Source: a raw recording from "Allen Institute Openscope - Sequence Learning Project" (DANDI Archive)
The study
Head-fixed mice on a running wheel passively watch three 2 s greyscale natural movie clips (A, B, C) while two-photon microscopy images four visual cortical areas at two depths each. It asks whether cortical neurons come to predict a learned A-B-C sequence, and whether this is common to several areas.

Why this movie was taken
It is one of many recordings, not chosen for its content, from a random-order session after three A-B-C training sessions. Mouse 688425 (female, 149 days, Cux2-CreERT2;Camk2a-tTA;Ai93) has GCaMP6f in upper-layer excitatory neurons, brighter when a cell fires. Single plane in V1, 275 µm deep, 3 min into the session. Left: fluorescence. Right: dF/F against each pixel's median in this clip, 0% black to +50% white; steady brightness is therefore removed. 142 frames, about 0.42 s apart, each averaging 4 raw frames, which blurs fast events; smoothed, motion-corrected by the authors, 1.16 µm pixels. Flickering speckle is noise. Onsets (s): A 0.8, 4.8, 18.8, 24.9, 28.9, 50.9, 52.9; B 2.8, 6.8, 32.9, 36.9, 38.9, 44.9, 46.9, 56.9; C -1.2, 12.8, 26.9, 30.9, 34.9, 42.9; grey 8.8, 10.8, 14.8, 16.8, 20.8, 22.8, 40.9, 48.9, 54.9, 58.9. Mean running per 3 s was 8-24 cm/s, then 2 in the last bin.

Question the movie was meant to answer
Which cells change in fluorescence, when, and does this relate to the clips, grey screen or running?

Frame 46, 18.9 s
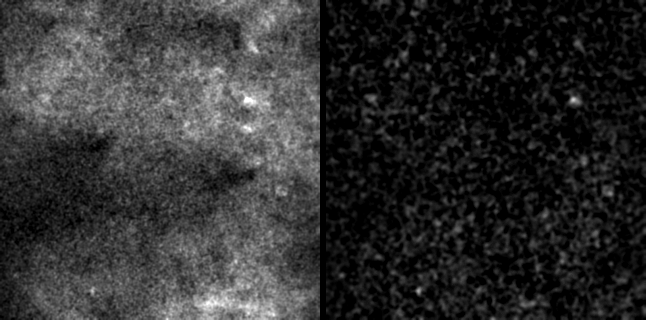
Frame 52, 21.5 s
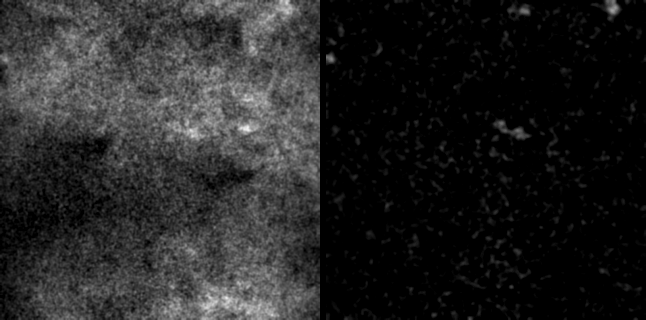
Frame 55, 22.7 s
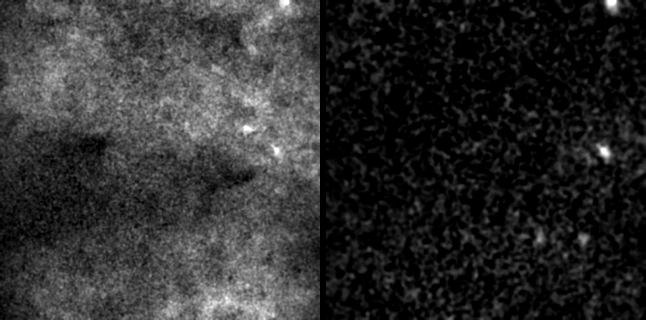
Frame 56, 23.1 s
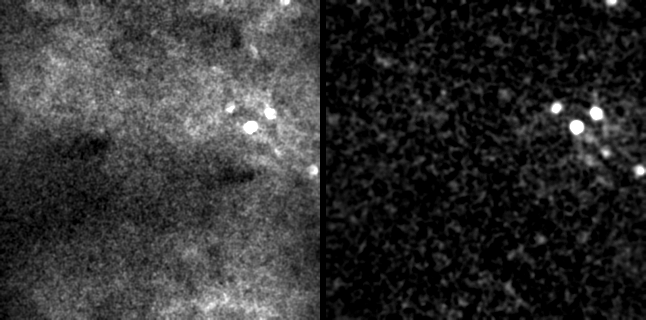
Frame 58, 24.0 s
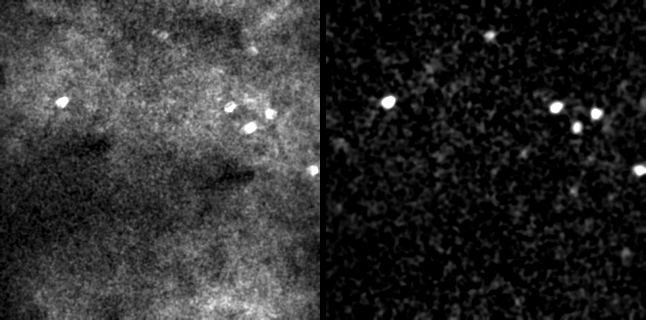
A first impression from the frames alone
One weak cell keeps appearing in grey periods: a grey-preferring neuron candidate. Seen: a site at what looks like the same position is raised at 16.8, 21.5-21.9, 42.1 (faint) and 50.5 s (faint). All four are in grey, about 0.7-2 s after the last clip ended or after a grey onset, and I do not see it clearly in the clip frames of the sheets. The notes report only the 21.5-21.9 s event and do not link the others. Known: some V1 neurons are suppressed by patterned stimuli and fire more to a blank screen. Inference: this cell may be released when the movie stops. Its rises oppose the falling diffuse signal, so neuropil does not easily explain them. Caveat: speckle is lower in grey, so a weak site is easier to see then, and two of the four rises are very faint.

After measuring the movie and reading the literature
One visual neuron brightens after movies stop
In one minute of recording from mouse visual cortex, one weakly active cell lit up about one second after a film clip gave way to a grey screen on four of six occasions, and after none of 20 clip onsets.

Tests that came out against the claim, or could not be run, come first. Field-wide significance needs surround subtraction: without it the site ranks 3rd of 145 and the family-wise p is 0.91. The number of sites answering at least 60% of grey onsets, one of 145, is not above shuffled labels (p 0.12). The whole hour, pupil, eye position, clip pixels and a pre-training session were not available.

What is seen is still clear. One soma-sized spot brightens four times with centroids agreeing to about one pixel, by 13-22% over 4% noise. All four follow a change from clip to grey: 4 of 6 such changes, 0 of 20 clip onsets. The event called faint at 50.5 s is the tail of a clear one at 50.2 s. With surround subtraction it is the strongest grey preference among 145 sites (family-wise p 0.0005), and removing any one event leaves p at 0.007-0.014. The reader feared weak sites are easier to see in grey; noise is nearly equal, and 300 silent positions show no subtraction bias, while this site also rises unsubtracted where every control falls or stays flat. Shifts and duplicate frames do not explain it. Averaging, excerpting and the constant median baseline cannot make timed events; the short excerpt limits the count.

The interpretation needs narrowing. A cell that likes grey should stay on in grey. This one rises 0.8-1.3 s after a clip ends, peaks at 1.2-1.8 s and fades in the second half of four-second grey runs. It followed A, B and C, so a delayed offset or grey-onset transient fits better. Release from suppression is untested: clip activity is -1.2% with subtraction and 0.0% without. With four events, arousal or chance keeps about 18%.

Elsewhere, only PM (1 of 4 other movies with grey) has convincing onset-locked cells: two at 7 of 8 grey onsets and 0-1 of 20 clip onsets. One of them also has a variable delay. Candidates in LM and another V1 movie prefer grey, but their onset counts match shuffles, and AM has none. In the same mouse's earlier V1 movie, without grey, the matched position is silent while two of three mapped neighbours are active: consistent, weak.

The record reports no responses and I found no paper for the dandiset. The nearest paper read, PMC10849505, already describes a V1 layer 2/3 subpopulation active about 300 ms after grey onset, largely independent of training. What remains new is a delay near one second after movie clips, in one cell; the full session would decide it.

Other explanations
1. Arousal, pupil or eye movement when the movie stops, or chance alignment of a sparse cell: about 18%. For: 4 of 6 only, no eye data, running only in 3 s bins, count of such sites not above shuffle (p 0.12). Against: site-level family-wise p 0.0005; rough odds of all four events in the late window 0.16^4 x 41 sites = about 0.03 (post hoc, my estimate).
2. Sustained suppressed-by-contrast or blank-preferring cell (first reader): about 12%. For: all events in grey, clip-independent. Against: ends within 4 s grey runs, ~1 s delay, no shown suppression. Outside events grey is slightly above clips with subtraction (+1.0 against -1.2%) but below without it (-0.7 against 0.0%).
3. Local luminance step (ON response to grey after a dark last frame): a subtype of the main reading, untested without the clip pixels; mixed preceding clips argue against one particular last frame.
4. Subtraction bias or quieter grey: about 2%; control positions show no bias and noise is nearly equal.
5. Motion, focus or spill from neighbours: about 3%; shifts <=0.4 px, the right member's largest event (26-28 s) is absent here. Axial movement cannot be excluded in one plane.

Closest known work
Nearest, PMC10849505 (opened): mouse V1 layer 2/3, visual-sequence training; a subpopulation is activated ~300 ms after onset of the grey period between sequences and another ramps up over 800 ms, present before training and largely unchanged (Fig. 6 caption). Same: V1 upper-layer calcium imaging, activity after the switch to grey. Left as new here: only a longer delay (~1 s) after 2 s movie clips in random order, in one cell.
PMC4537103 (opened): V1 late reactivation lasting ~2 s after brief grating flashes in awake mice; similar delay, but their LFP showed none for flashes over 200 ms.
PMC9020820 (opened): suppressed-by-contrast units in mouse dLGN; same sign, other structure, defined with gratings.
PMC5958066 (abstract only): parietal cells that respond to omission of a cued touch.
PMC12094227 (abstract only): no discernible spiking response to image omission in visual cortex.
PMC7092962, PMC6071196 (opened): the passages returned report no grey or offset preference.

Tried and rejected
Subtraction bias and noise difference (300 control positions); image shift and duplicates; running at 3 s bins; spill-over from neighbours; dependence on one event (leave-one-out); steady grey firing. Not rejected: arousal, eye movement, axial focus. Withdrawn: that LM and the other V1 movie hold the same kind of onset-locked cell; their counts are no higher than shuffles. A second grey-leaning site here, (51,18), family-wise p 0.0065, has one of four events in a clip and was not pursued. The last literature search was refused at the limit.
Processing: excerpting to 1 of ~66 min limits this to six usable grey onsets. Averaging 4 frames blurs timing to 0.42 s but cannot make a cell appear only in grey. The clip-median baseline is one constant per pixel and cannot create timed events; it does remove any steady level.

